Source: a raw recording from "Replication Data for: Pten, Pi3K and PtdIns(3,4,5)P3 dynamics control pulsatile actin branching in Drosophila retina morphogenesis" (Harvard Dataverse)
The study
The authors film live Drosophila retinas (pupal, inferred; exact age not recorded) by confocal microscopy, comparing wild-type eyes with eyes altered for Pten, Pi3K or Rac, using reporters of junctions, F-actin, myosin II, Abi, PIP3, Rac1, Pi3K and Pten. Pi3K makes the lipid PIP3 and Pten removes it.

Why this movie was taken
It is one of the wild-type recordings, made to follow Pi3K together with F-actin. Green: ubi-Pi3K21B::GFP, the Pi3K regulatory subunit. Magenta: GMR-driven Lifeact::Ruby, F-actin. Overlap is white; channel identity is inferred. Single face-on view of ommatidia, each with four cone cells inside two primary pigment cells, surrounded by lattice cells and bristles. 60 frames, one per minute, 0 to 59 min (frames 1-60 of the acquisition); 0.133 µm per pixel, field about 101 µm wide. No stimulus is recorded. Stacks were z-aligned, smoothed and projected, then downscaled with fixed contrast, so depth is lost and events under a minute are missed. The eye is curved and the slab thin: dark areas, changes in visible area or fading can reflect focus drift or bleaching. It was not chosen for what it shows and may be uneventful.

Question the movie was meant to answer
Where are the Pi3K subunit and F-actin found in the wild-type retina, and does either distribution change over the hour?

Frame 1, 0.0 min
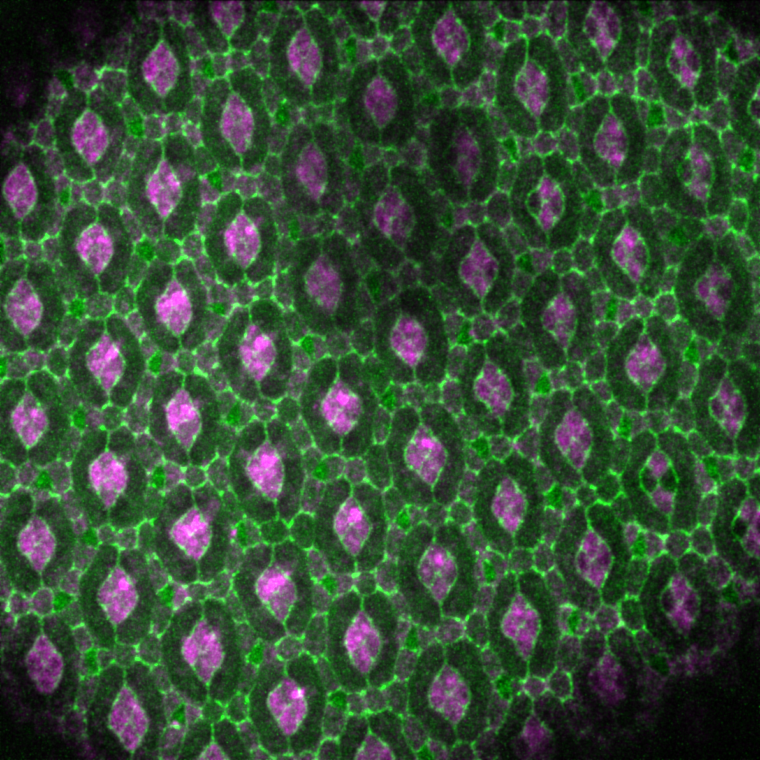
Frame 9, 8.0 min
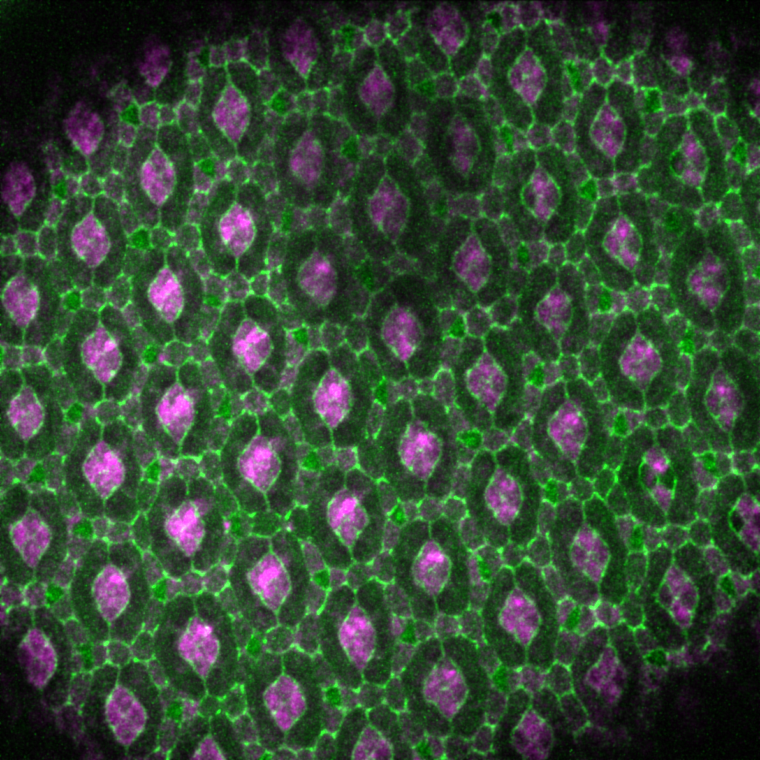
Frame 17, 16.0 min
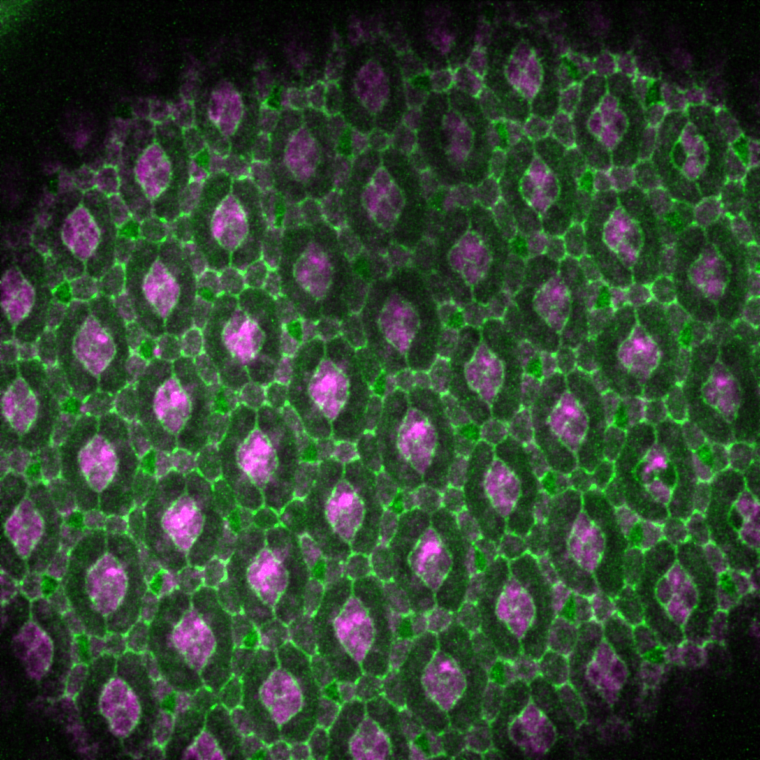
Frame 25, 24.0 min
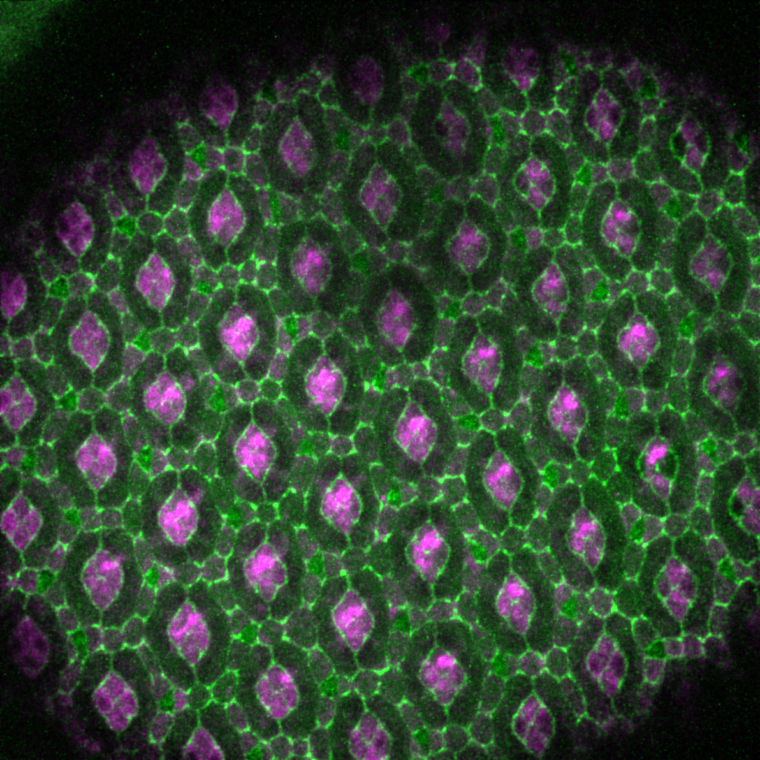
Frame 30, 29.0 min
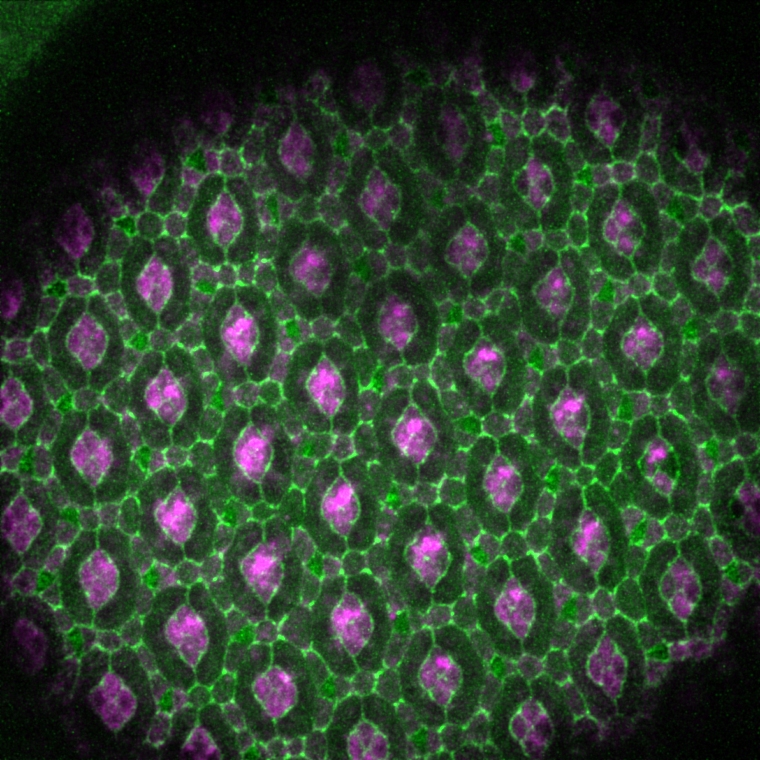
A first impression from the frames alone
Pi3K21B and F-actin pulse together at single lattice contacts, with F-actin simultaneous or slightly ahead. Seen: Pi3K21B brightens and dims at individual lattice edges and vertices over about three minutes while its tissue-wide level is steady. As recorded in the notes, F-actin at the same site follows (correlation about 0.2-0.35), with almost no match 2-3 µm away. Known: PIP3 can promote Rac-driven branched actin, and lattice contacts have actomyosin oscillations. Inference: the Pi3K subunit may be recruited with or just after each actin burst, which would suit feedback or self-limitation better than Pi3K acting only as a fixed upstream trigger. Membrane crowding, contact folding or scan order could produce the same match.

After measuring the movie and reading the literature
Actin flickers slightly before Pi3K at cell contacts
In three movies of living fly eyes, the actin skeleton and a subunit of the signalling enzyme Pi3K flicker together at cell contacts, and on average actin comes a fraction of a minute earlier, but whether actin brings Pi3K there or squeezing of the membrane makes it look so was not tested.

The decisive tests, a neutral membrane marker and a perturbation, could not be run, so what follows supports a timing and not a cause.

The lattice of the fly retina is a net of small cells whose shared contacts lengthen and shorten repeatedly. The reader proposed that a Pi3K subunit and F-actin pulse together at single contacts, with actin level or slightly ahead. After stabilising the tissue and removing regional and slow changes, both signals fluctuate by about 10%, in pulses of two to three frames. In the main movie they correlate positively at 686 of 887 vertices, and actin predicts Pi3K a minute later better than the reverse at 554 of 887. Over three movies actin leads at 1592 of 2559 vertices, against 1269 with shuffled partners. It is thus a modest average tendency; over a third of vertices do not show it and one of six segments is marginal. The lead is about 0.2-0.6 min, shorter than the frame interval.

Could processing have produced it? Reversing time reverses the lag, and registering on either channel alone keeps it. Leakage is slight, and tissue motion shows that green is not recorded later than red in two movies; the third moves too little to tell. Projection is harder to dismiss: with depth lost, folding or vertical movement of a contact could brighten both channels, though it would not obviously put one ahead.

Several measurements narrow the claim. The joint fluctuation is also present in cell interiors, at similar strength; only the lead is mostly confined to contacts. Cone cells and, in three segments, bristle cells show small asymmetries of the same sign. Pi3K is brightest when the contact is short, as expected if shortening squeezes any junctional protein together. Actin contraction followed by crowding would then place Pi3K after actin without recruitment. Regressing out contact length lowers the match only modestly and keeps the lead, but measured length is smoothed and noisy, so crowding remains a likely contributor.

Peak order also does not identify the driver. In Dictyostelium waves, the nearest case that I opened, a signalling network can drive actin and still peak later (PMC6413885). Pi3K acting upstream is therefore not contradicted, and feedback stays an inference.

The source paper is about Pi3K and pulsatile actin, as its title says, but its text was not available; whether it reports this lag is unknown. The joint pulsing is probably part of the authors' account (inference). What may be new is the small actin lead. Imaging Lifeact, Pi3K21B and a neutral membrane marker every 5-10 s would decide it.

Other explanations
1. Pi3K specifically recruited after each actin rise (feedback): lead concentrated on contacts and residue after length correction fit; no membrane normaliser, no perturbation. About 0.2.
2. Membrane crowding, folding or z-motion only: fits the anticorrelation with length and the interior co-fluctuation; the shallow slope and the residue speak against it but are not decisive. As sole cause about 0.2; as contributor likely.
3. Pi3K upstream with slower build-up and decay, so its peak trails actin. Peak order does not identify the driver (said of coupled waves in PMC6413885). Not excluded, compatible with the best explanation.
4. Sequential channel scanning: would need green later by 0.2-0.6 min; measured slightly earlier in main and other2. Under 0.05 there; other3 moves too little to test, and a small unexplained negative offset remains in main.
5. Leakage, compression or shared noise; also gives no lag. Under 0.03.
6. Registration: contaminates zero lag (negative in bristles), but the lead survives green-only and red-only registration and flips with reversed time. Under 0.03.

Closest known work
Nearest paper opened: PMC6413885 (passages read). Dictyostelium cortical waves; coupled Ras/PI3K/PIP3 and Rac/F-actin networks, F-actin feeding back on signalling, and an explicit statement that peak order does not reveal the driver. Same: co-pulsing, feedback idea. Differs: single cells and travelling waves, PIP3 reporter. Left as new, if the source paper does not report it: the sub-minute actin lead over a Pi3K subunit at epithelial contacts.
Source paper (no PMC id; record only): same tissue and reporters; lag could not be checked.
PMC5813501 (passages read): hypothesis of positive feedback from actin cups to PIP3.
PMC11001887 (passages read): Drosophila follicle actomyosin and Rac1 pulses; no Pi3K timing in the passages seen.
PMC3737352 (abstract only): PIP3 suffices to induce actin structures, the opposite arrow.

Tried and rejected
Rejected: scan-order delay in the two movies with enough motion, with injected delays as positive control; leakage and compression crosstalk; registration as source of the lead, by reversed time and single-channel registration; local area or edge length as measured as the sole cause. Set aside: total intensity, brightness times length, 0.35-0.42, dominated by shared length. Corrected: contact-specific co-pulsing, since interiors co-fluctuate too; fit bias of 0.15 min. Not run: neutral membrane marker, perturbation, PIP3 and Abi movies, not on offer.

